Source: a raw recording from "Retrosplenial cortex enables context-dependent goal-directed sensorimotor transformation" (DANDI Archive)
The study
Thirsty head-fixed mice learn to lick for water within 1 s of a 3 ms single-whisker deflection, but only under one of two background noises, which alternate every 20 trials; licking after a 10 ms tone is always rewarded. The authors ask how context changes cortical activity flow from sensation to movement.

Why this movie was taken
It is one excerpt of many sessions in calcium-indicator and calcium-insensitive control mice, not chosen for its content. Awake mouse PB177 (jRGECO1a, line inferred), left dorsal cortex through cleared skull; single cells not resolved. Grey is dF/F, black -3.6% to white +7.9%, minus each pixel's 25th percentile; brighter means more population calcium, but blood volume also alters brightness (no haemodynamic, motion or bleaching correction). Anterior right, lateral up, midline bottom; top right corner is outside the brain. Approximate atlas positions (x, y %): whisker S1 (36,42), whisker S2 (34,26), auditory (26,18), tongue/jaw M1 (74,52), whisker M1/M2 (70,81), retrosplenial (43,90). 200 frames, 0.15 s apart (15 raw frames averaged), 0-29.85 s; 27.8 µm pixels. Pink noise (whisker unrewarded): whisker deflections at 2.9 and 11.7 s, no-stimulus trial at 20.5 s; no lick responses; other movements unlisted.

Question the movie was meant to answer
Does cortical fluorescence change around whisker deflections in the unrewarded context, where and when, and how does this compare with periods without stimulus?

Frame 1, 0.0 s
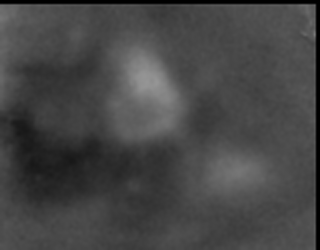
We are looking at the left dorsal cortex of an awake mouse, where the jRGECO1a signal sums calcium entry across thousands of neurons and their processes per region. A whisker deflection normally travels through brainstem and thalamus to whisker S1, which excites whisker S2 and, through long-range axons, whisker M1/M2. In trained mice, activity can then reach tongue/jaw M1 and drive licking. Here the pink noise signals that whisker touch earns nothing, so the test is how far the two deflections spread when no lick follows, compared with a no-stimulus trial.

Almost three seconds before the first deflection, the cortex is already unevenly active. Fluorescence is raised in a patch anterior to whisker S2 and reaching the anterior side of whisker S1, probably partly face somatosensory cortex, and in a weaker frontal patch between tongue/jaw M1 and whisker M1/M2. Posteromedial cortex, probably including visual areas, sits low. Paired sensory and frontal patches would fit spontaneous whisker or facial movement, or ongoing activity in connected areas, but one frame cannot tell these apart, and the posterior low could be reduced activity or more blood absorbing light. Any evoked response must therefore be judged against this shifting baseline.

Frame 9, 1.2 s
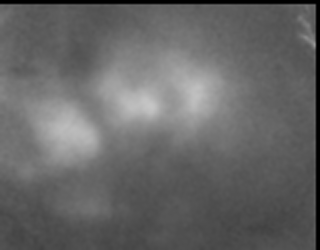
With no deflection delivered yet, posterior and somatosensory cortex generate a succession of brief population events. Within about 0.2 s the low posteromedial cortex brightens, peaking in a band probably spanning medial visual and retrosplenial areas; by 0.5 s this has gone and posterior cortex is low again. From 0.8 s a patch rises posteromedial to whisker S1, probably in visual or parietal areas, alongside a weaker strip anterior to whisker S1. By 1.1 s two strong foci have joined, one around whisker S1 and one anterior to it, probably in face cortex. By 1.2 s activity extends toward whisker S2, while the earlier frontal patch has faded.

Such fast reversals fit synchronous neuronal calcium entry better than slow blood-volume change, making the latter a less likely main cause of the initial posterior low. Whisking or facial movement could drive the somatosensory foci, but unlisted movements leave internally generated activity equally possible. Whisker S1 brightening alone therefore cannot identify a deflection response.

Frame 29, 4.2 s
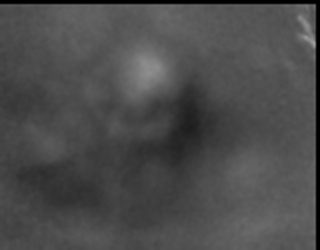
Around the first deflection, cortex between whisker S1 and tongue/jaw S1, probably anterior barrel and face cortex, erupts out of a deep low. From 1.65 to 2.7 s retrosplenial and then probable visual cortex dim, visual cortex strengthens again, and limb and frontal areas fall low. At 2.85 s, in the interval containing the deflection, the face-side patch jumps by about 6.5% to near 6%, while whisker S1 and S2 rise only to about 2%.

Touch could have triggered this, but the rise may have begun before it and lies anterior to whisker S1, so rebound from the low or facial movement fits as well. In another session of this mouse, deflections raised a compact whisker S1 focus one interval later. Here too, a faint focus emerges at whisker S1 and more weakly at S2 at 3.0 s, although fading of the neighbouring patch could exaggerate it. By 3.15 s activity is strongest in probable limb and trunk cortex, peaking at about 4%. At this sampling, an S1-to-S2-to-motor sequence would be blurred.

By 3.75 s the former face-side patch is low, and at 3.9 s a band of about 3% runs through tongue/jaw S1 and M1, without a lick response. By 4.2 s this has faded and a small focus lies anterior to whisker S2.

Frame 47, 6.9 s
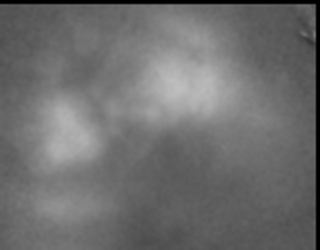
Between trials, with no deflection delivered, the cortex produces a strong whisker and face burst and then a very widespread shutdown. At 4.35 s activity rises to about 6% between whisker S1 and face cortex while posterior cortex falls low; by 4.5 s the peak lies in whisker S1, with visual cortex also active. This whisker S1 activity exceeds that around the first deflection and needs no touch at that moment.

Lows begin at 4.8 s, and at 4.95 s more than a third of the imaged field lies deeply below baseline, including whisker S1, S2, face cortex and tongue/jaw M1. Visual cortex and a small whisker S1 focus recover by 5.1 s, leaving face or mouth cortex and tongue/jaw M1 low together. Orofacial sensory and motor areas are reciprocally connected in other work, so their shared low is probably a coordinated drop in firing, perhaps as facial movement pauses. In a related whisker task, orofacial cortex is suppressed immediately after the whisker stimulus [PMC8285666]; this low comes 2 s later. A vessel outline at 5.1 s suggests brain motion may contribute.

Face cortex dips again at 5.55-5.7 s as probable limb cortex becomes active. Frontal cortex recovers last, activity is nearly even by 6.5 s, and face and posterior patches rise together by 6.9 s.

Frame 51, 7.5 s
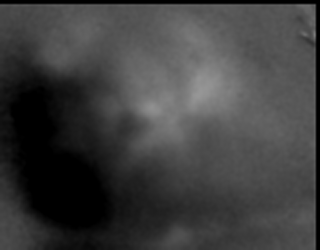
Without any deflection, posterior cortex now drops abruptly, adding to the sudden lows already seen between trials. At 7.0 s the probably visual patch behind whisker S1 and the face patch peak together. By 7.2 s a low opens in probable limb cortex as face activity shrinks to its anterior part, and by 7.4 s this low extends posteromedially and the visual patch fades. At 7.5 s probable visual cortex and its medial neighbours fall below the display floor, a deep low covering about a fifth of the imaged field, while face cortex and a small focus at the anterior edge of whisker S1 stay raised.

A regional pause in firing, perhaps a suppressed state spreading between areas, could explain the order. In Thy1-jRGECO1a mice, visual cortex fluorescence halves in about 110-180 ms [PMC6181368], so calcium clearance could contribute to a fall within 0.15 s if tonic activity had raised the preceding level. Blood volume normally changes more slowly, and a calcium-insensitive recording from another mouse shows no local falls this large in central cortex. Motion or an optical artefact still cannot be excluded.

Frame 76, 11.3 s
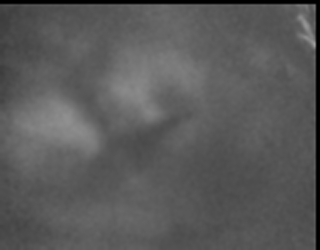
With still no deflection, cortex produces repeated whisker and face events, so whisker S1 activity does not require the stimulus. The posterior low has already reversed by 7.65 s, one interval after it appeared, which is too brief for a typical blood-volume response alone. Whisker S1 and visual cortex dip again at 7.8-7.95 s before foci appear in lateral visual cortex, whisker S1 and face cortex at 8.1 s. At 8.55 s a compact burst reaches about 7% between whisker S1 and face cortex, with S2 also raised, while limb cortex is low and a weak focus lies between tongue/jaw and whisker motor areas; it has largely faded by 8.7 s. Self-generated whisking could engage such sensory and motor areas together, but spontaneous network activity could too.

After a nearly even state at 9.3 s with only face cortex raised, whisker S1 and face cortex rise more slowly, peaking at 10.05-10.2 s as lateral visual cortex falls. By 10.65 s activity is centred in probable limb and trunk cortex at about 3%, before any second touch; whether it spread there or arose separately is unclear. At 11.3 s visual cortex has rebounded and whisker S1 is moderately active, so the second deflection, due in 0.4 s, will probably meet a whisker cortex already raised.

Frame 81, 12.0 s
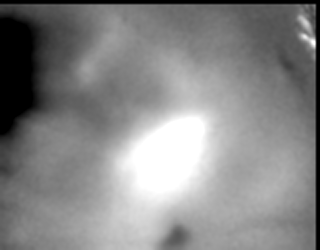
Within about 0.3 s of the second deflection, the cortex produces its strongest event so far, centred in probable limb and trunk cortex rather than whisker S1. Just beforehand, visual cortex dims and whisker S1 largely fades, so my expectation that touch would meet a raised whisker cortex was wrong. At 11.7 s faint rises appear at whisker S1 and S2, the places where touch should arrive first, but they are small enough to occur by chance. By 11.85 s a compact focus appears medial and anterior to whisker S1 on a broad rise; by 12.0 s it exceeds the display ceiling and extends posteromedially. Whisker S1 and S2 reach only about 2-2.5%, whereas frontal motor areas, including tongue/jaw M1, reach about 4%, with a weak strip between S2 and auditory cortex.

Probable limb and trunk cortex also became active after the first deflection, but did so at 10.65 s without touch, so timing alone does not establish a response. Limb movement or a startle-like reaction, sending sensory and motor signals into limb cortex, probably explains it better than whisker input alone. Edge structures outside the brain change most strongly here, which supports movement; the sharply bounded posterolateral low therefore need not mean silenced neurons.

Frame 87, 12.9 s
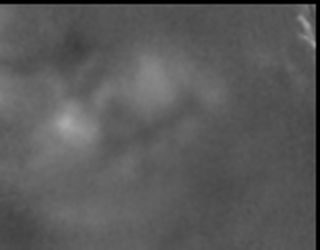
The limb and trunk event ends as a transient, and tongue/jaw M1, which had joined the broad rise at about 4%, falls with it instead of sustaining activity, which fits the absence of a lick response. The population probably stops firing in synchrony and clears its calcium: the signal leaves saturation by 12.45 s and is close to its surroundings by 12.9 s, a decay plausible for jRGECO1a and fast for blood volume. The last saturated part, at 12.3 s, is anterolateral, probably forelimb cortex, either because it fired longer or because it peaked higher; saturation hides which.

The sharply bounded posterolateral low disappears by 12.2 s, strengthening the motion or optical explanation. A small focus near auditory cortex and whisker S2 peaks around 12.2-12.3 s, possibly reflecting touch, accompanying sound or the same movement, then fades. Face cortex stays moderately active while whisker S1 remains low. By 12.8 s a probable lateral visual focus emerges, resembling those seen between trials, so ongoing activity is probably taking over again.

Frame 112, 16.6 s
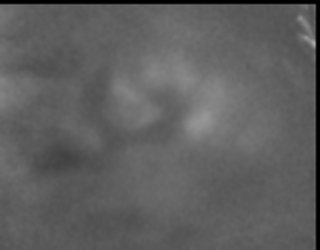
Orofacial sensory and motor cortex undergo a second paired shutdown, deepest 2.4 s after the second deflection. At 13.5 s whisker S1 and face cortex are strongly active while limb and medial cortex are low. From 13.8 s probable mouth cortex and tongue/jaw M1 fall together, reaching the display floor at 14.1 s. Visual cortex is raised early in the low but dips at 14.1-14.25 s, whereas a small whisker S1 focus persists until 14.1 s. At 14.4 s whisker S1, face and visual cortex flare again while mouth and frontal cortex are still recovering, so this is probably a repeatable withdrawal of activity from linked areas.

Since the earlier low was deepest 2.1 s after the first deflection, a delayed effect of touch is possible; a match after the no-stimulus trial would argue against it.

Probable visual cortex then rises broadly through 15.75 s and has collapsed by 16.05 s. At 16.2 s limb and trunk cortex produces a strong burst, reaching about 7% and closely repeating the pattern of the 12.0 s event, including the strip near S2. It comes 4.5 s after touch as edge structures outside the brain change, so it probably accompanies body movement, and the limb pattern needs no immediate deflection. By 16.6 s whisker S1, face and probable forelimb cortex are moderately active.

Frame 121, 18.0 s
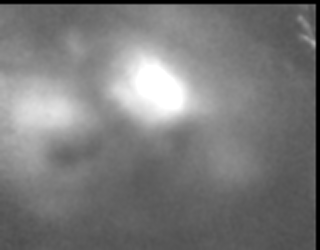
Face and anterior whisker cortex produce a burst that saturates the display at 18.0 s, more than 6 s after the last deflection and before the no-stimulus trial. A very large event therefore needs no whisker stimulus, so the size of the 12.0 s event alone no longer argues that touch caused it.

Activity first withdraws. Probable visual cortex falls by 16.8 s while whisker S1 and face cortex stay moderately active, and by 17.1 s the low includes whisker S1 and reaches toward face cortex. After partial recovery at 17.4 s, new lows open in limb cortex, then posteriorly, as a focus forms between whisker S1 and face cortex at 17.7 s. This focus fades at 17.85 s, and the same region then jumps by more than 7% within one interval, with whisker S1, S2 and mouth cortex rising to about 4-5%. Visual cortex and, weakly, frontal cortex between tongue/jaw and whisker motor areas are also active.

Synchronous firing rebounding from a suppressed state could explain this, as could facial movement engaging sensory and motor areas. The rapid lows may still include optical effects.

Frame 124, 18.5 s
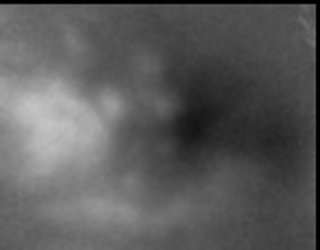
The face-cortex burst collapses within about 0.5 s, and orofacial sensory and motor cortex then enter a paired low, a shallower version of those around 5 and 14 s. The burst first resolves into two parts, and by 18.3 s mainly its anteromedial part remains, as synchronous firing probably ends and calcium is cleared. By 18.5 s lows of about 2% lie just anterior to the former burst and around tongue/jaw M1, while visual cortex and a small whisker S1 focus stay raised. This recurrence almost 7 s after touch weakens my suggestion that the low follows a deflection by a fixed delay.

The deepest low lies beside the former burst, so it is not simply exhaustion of the same neurons; lateral inhibition or withdrawn shared drive could explain it. A brief interruption of tonic firing could produce a fall of this size within 0.15 s, though an optical contribution remains possible.

Visual activity meanwhile expands medially and forward, and posteromedial cortex, probably retrosplenial, swings from low to a raised band between 18.3 and 18.5 s.

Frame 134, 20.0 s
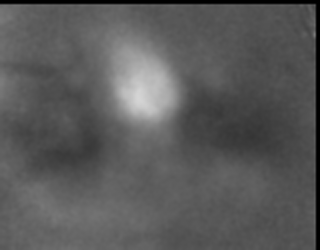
Whisker and neighbouring face cortex produce strong events up to half a second before the no-stimulus trial, so that control also starts from an unsettled baseline. The paired orofacial low reverses by 18.6 s as foci rise in face cortex and, most compactly, in whisker S1, joined at 18.75 s by probable forelimb cortex and weaker tongue/jaw M1 activity. This is the clearest isolated whisker S1 focus so far, at almost 6%, and it comes without touch. Retrosplenial cortex is active at the same time. Face activity collapses by 18.9 s, but visual cortex and whisker S1 persist, and by 19.2-19.65 s activity strengthens again from whisker S1 into face cortex.

At 19.8 s this activity drops across nearly all these areas, and one interval later a new compact event appears between whisker S1, S2 and face cortex, reaching about 6% by 20.0 s with visual cortex low. Such an off-on switch could be local recurrent excitation after a brief pause, or sensory feedback from whisking or facial movement. Edges shifting outside the brain at 19.2-19.6 s suggest movement and may also add optical changes. Tongue/jaw M1 becomes moderately low, so orofacial sensory and motor areas are not always suppressed together.

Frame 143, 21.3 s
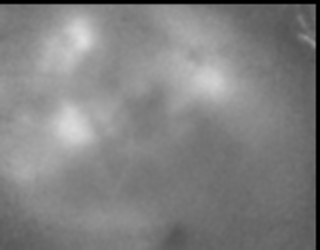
Without any whisker deflection, the cortex again passes from burst to suppression to rebound, so this sequence is probably internally generated or tied to unlisted movement. The whisker S1 and face event shifts toward whisker S2 by 20.1 s. Just before the no-stimulus trial, at 20.4 s, a low replaces its anterior part and reaches weakly toward tongue/jaw M1. Unlike at 18.5 s, the low overlaps the burst, as local inhibition or refractoriness might produce. A fall over about 0.3 s is compatible with calcium clearance once firing stops, although a thin edge beside it suggests motion too.

After trial onset, no compact whisker S1 focus emerges, unlike the faint rises after the two deflections. Probable mouth cortex and lateral visual cortex instead strengthen together until about 21.0-21.15 s, followed at 21.3 s by an auditory focus and a broad rise, perhaps arousal. Auditory activity here weakens my touch-or-sound reading at 12.2 s. Limb and trunk cortex shows no early focus, but its bursts at 10.65 and 16.2 s came without touch, so one quiet control hardly links the earlier limb rises to the deflections.

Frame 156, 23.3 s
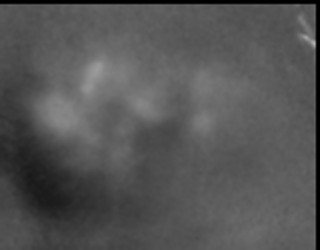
The cortex leaves its broad raised state, then strongly activates limb and trunk cortex without a whisker deflection. Visual, auditory and probable mouth activity is still elevated at 21.9 s but drops almost everywhere by 22.2 s. Reduced arousal or movement could withdraw shared drive, but edges outside the brain change at the same time, so motion or optics may contribute to this uniform fall.

A small focus, probably in forelimb cortex, appears by 22.2 s and erupts at 22.35-22.5 s into a limb and trunk burst of almost 7%, with nearly the same pattern as the events at 12.0 and 16.2 s. Edge structures outside the brain change sharply at its onset, as they did then, so this recurring pattern probably accompanies body movement. It fades through 22.65 s and is over by 22.9 s, when arcs of weaker activity border anterior whisker S1 and probable visual cortex. It begins almost 2 s after trial onset, so the short latency at 12.0 s could be an evoked movement or coincidence.

No paired orofacial low appears near 22.8 s, but the one at 18.5 s already showed that touch is not needed shortly before it. By 23.3 s posteromedial cortex is low beside a persisting visual focus, a weaker version of the drop at 7.5 s.

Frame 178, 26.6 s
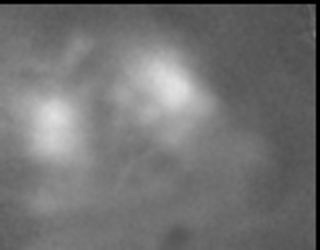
Well after the no-stimulus trial, cortex swings twice between suppression and strong activity without touch. At 23.9 s probable limb cortex and cortex anterior to the face area are low; at 24.0 s face cortex bursts to about 6%, posterior cortex drops at 24.15 s, and by 24.3-24.5 s probable limb and trunk cortex rises to over 5% as medial and frontal cortex rise broadly. A similar order, low, then face-side burst, then limb rise, surrounded the first deflection, so that sequence now looks more like spontaneous rebound or body movement.

By 24.9 s face cortex has become low, while visual cortex builds to a strong patch by 25.8 s; its centre then dims by 25.95 s. At 26.1 s face cortex bursts again to almost 7%. At 26.25 s posterior cortex, including visual and retrosplenial areas, falls below the display floor, a deep low covering about a fifth of the imaged field, as at 7.5 s, and by 26.4 s it has rebounded to about 5%. Such a brief, reversible pause fits suppressed firing and rebound better than blood volume, although motion may contribute.

By 26.6 s face and visual cortex are strongly active together, as at 7.0 s. Shared arousal or movement-related input could synchronise these distant populations, with tongue/jaw M1 only weakly involved.

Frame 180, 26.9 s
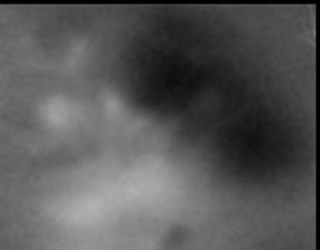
Orofacial sensory and motor cortex shut down together again, this time with the frontal part leading. By 26.7 s a deep low has formed around anterolateral motor cortex, between the tongue/jaw and whisker motor areas, while face cortex has only lost its burst. By 26.9 s face cortex is also low, and the frontal low is centred closer to tongue/jaw M1. Withdrawal of motor drive, for example as a facial movement stops, could then remove feedback to face cortex, but two frames cannot establish that direction, and both areas had already dipped together at 26.4 s. The low now covers the former burst, so local inhibition or refractoriness is possible here, unlike at 18.5 s. Coming 15 s after touch, it confirms that no recent deflection is required.

Visual cortex outlasts the face burst, then shrinks to a weak focus as a band rises from probable retrosplenial or medial visual cortex into limb and trunk cortex. A small whisker S1 focus again borders the low. Loss of face-cortex signal within 0.3 s is compatible with fast jRGECO1a decay after firing stops, so a neuronal pause is plausible, with some optical or motion contribution possible.

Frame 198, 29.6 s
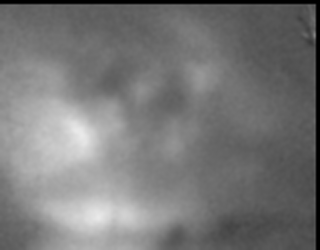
The cortex deepens and then leaves the paired orofacial low, before shifting its strongest activity to posterior areas, 9 s after the no-stimulus trial. At 27.0-27.15 s face and mouth cortex and tongue/jaw M1 reach the display floor, with visual cortex also low, while probable trunk or parietal cortex peaks. Frontal cortex, which fell first, also recovers first: by 27.3 s weak frontal activity near tongue/jaw M1 has returned while face cortex stays low. This fits my motor-drive suggestion without proving it. Visual cortex holds a strong patch from 27.8 s, outlasting small foci around whisker S1. Face cortex rebounds at 28.4-29.1 s and fades as visual and probable retrosplenial cortex surge together, each to about 6%, at 29.4-29.6 s. These areas are interconnected in other work, so shared arousal or movement-related input is plausible, although an edge shift outside the brain suggests motion too.

Overall, fluorescence changed with both deflections, a face-side burst in the first deflection's own interval and a limb and trunk event within 0.3 s of the second, plus only faint foci at whisker S1 and S2. Both large patterns recurred without touch, so two deflections and one control cannot isolate a response; averaged trials, movement tracking and calcium-insensitive controls could.

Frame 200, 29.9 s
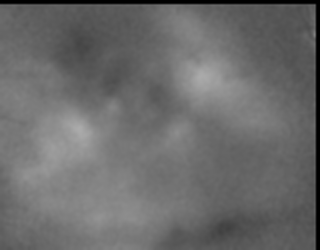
The posterior event fades and orofacial cortex becomes relatively more active, again without a stimulus. Probable retrosplenial cortex loses about 40% of its raised signal in the first 0.15 s and more than half by 29.9 s, while visual cortex dims over both steps and still holds a weak patch. The two areas therefore decline together, retrosplenial cortex somewhat faster, at a rate jRGECO1a decay can follow once synchronous firing stops. Because the edge structures outside the brain also fade, motion or optics may have added to the retrosplenial peak, so its synchrony with visual cortex is not purely neuronal evidence.

Meanwhile, probable mouth or face cortex peaks at 29.7 s, then dims slightly as weaker activity extends toward the anterolateral side of tongue/jaw M1. Facial movement or reciprocal sensory-motor connections could link them. Whisker S1 keeps only a tiny focus and the region near auditory cortex becomes low, so the recording ends with cortex still fluctuating rather than at rest.

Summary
In awake cortex, whisker touch normally reaches whisker S1 through brainstem and thalamus, then S2 and motor areas. Here jRGECO1a reported regional population calcium dominated by fast ongoing activity, probably linked partly to movement and arousal. At 0.0 s, probable face and frontal cortex were already raised. Face-side cortex anterior to whisker S1 jumped to about 6% at 2.85 s, the interval containing the first deflection, followed by a modest limb and trunk rise at 3.15 s. The second deflection was followed by a saturating limb and trunk burst (11.85-12.0 s), in which frontal motor areas including tongue/jaw M1 rose to about 4%, and which had decayed by 12.9 s without a lick response. Between trials, similar face bursts came at 4.35, 8.55, 18.0, 24.0 and 26.1 s, and limb bursts at 16.2, 22.35 and 24.45 s. Face or mouth and frontal cortex became low together around 5.0, 14.1, 18.5 and 27.0 s, the first time across more than a third of the field. Posterior cortex fell below the display floor for one interval at 7.5 and 26.25 s. At 29.9 s, visual and face cortex were still unevenly active. Rapid rises, and brief falls followed by rebound, fit neuronal calcium, with motion or optical contributions possible.

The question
Partly answered. Fluorescence changed with both deflections, but differently: face-side cortex at 2.85 s, perhaps partly before touch, and limb and trunk cortex 0.1-0.3 s after the second. Faint local foci at whisker S1 and S2 followed both (3.0 and 11.7 s), where this mouse's responses appear in another session, and whisker S1 showed none at the no-stimulus onset; they are small and could be chance. No S1-to-S2-to-motor sequence was resolved. Mouth, visual and then auditory activity rose at 21.0-21.3 s in the no-stimulus trial. The large patterns recurred without touch: limb bursts at 16.2 and 22.35 s nearly repeated the 12.0 s pattern, and whisker S1 alone was stronger at 4.5 and 18.6 s. Two deflections and one control cannot establish a touch response, and this excerpt cannot test context because it contains no rewarded block.

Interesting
1. Face or mouth and frontal cortex became low together four times, usually with a small whisker S1 focus persisting or returning within 0.15 s. This could reflect withdrawn motor drive and facial feedback; at 26.7-26.9 s the frontal low came first. Recurrence is fairly secure, mechanism and order uncertain. Facial video, electrophysiology and frontal silencing could test it.

2. Limb and trunk cortex repeated nearly the same pattern at 12.0, 16.2 and 22.35 s, each time as structures outside the brain changed. Body movement is the likely common cause, so the 12.0 s event may be a movement that touch evoked or merely preceded. Confidence in recurrence is high, in cause moderate; body video could decide.

3. Posterior cortex dropped abruptly at 7.5 and 26.25 s and rebounded within one interval. A brief suppressed state is plausible: jRGECO1a half-decay can be 110-180 ms in Thy1 mice [PMC6181368], and a calcium-insensitive recording from another mouse lacked local falls this large in central cortex. Confidence is moderate. Faster imaging with reflectance correction and silicon-probe recordings could separate the causes.

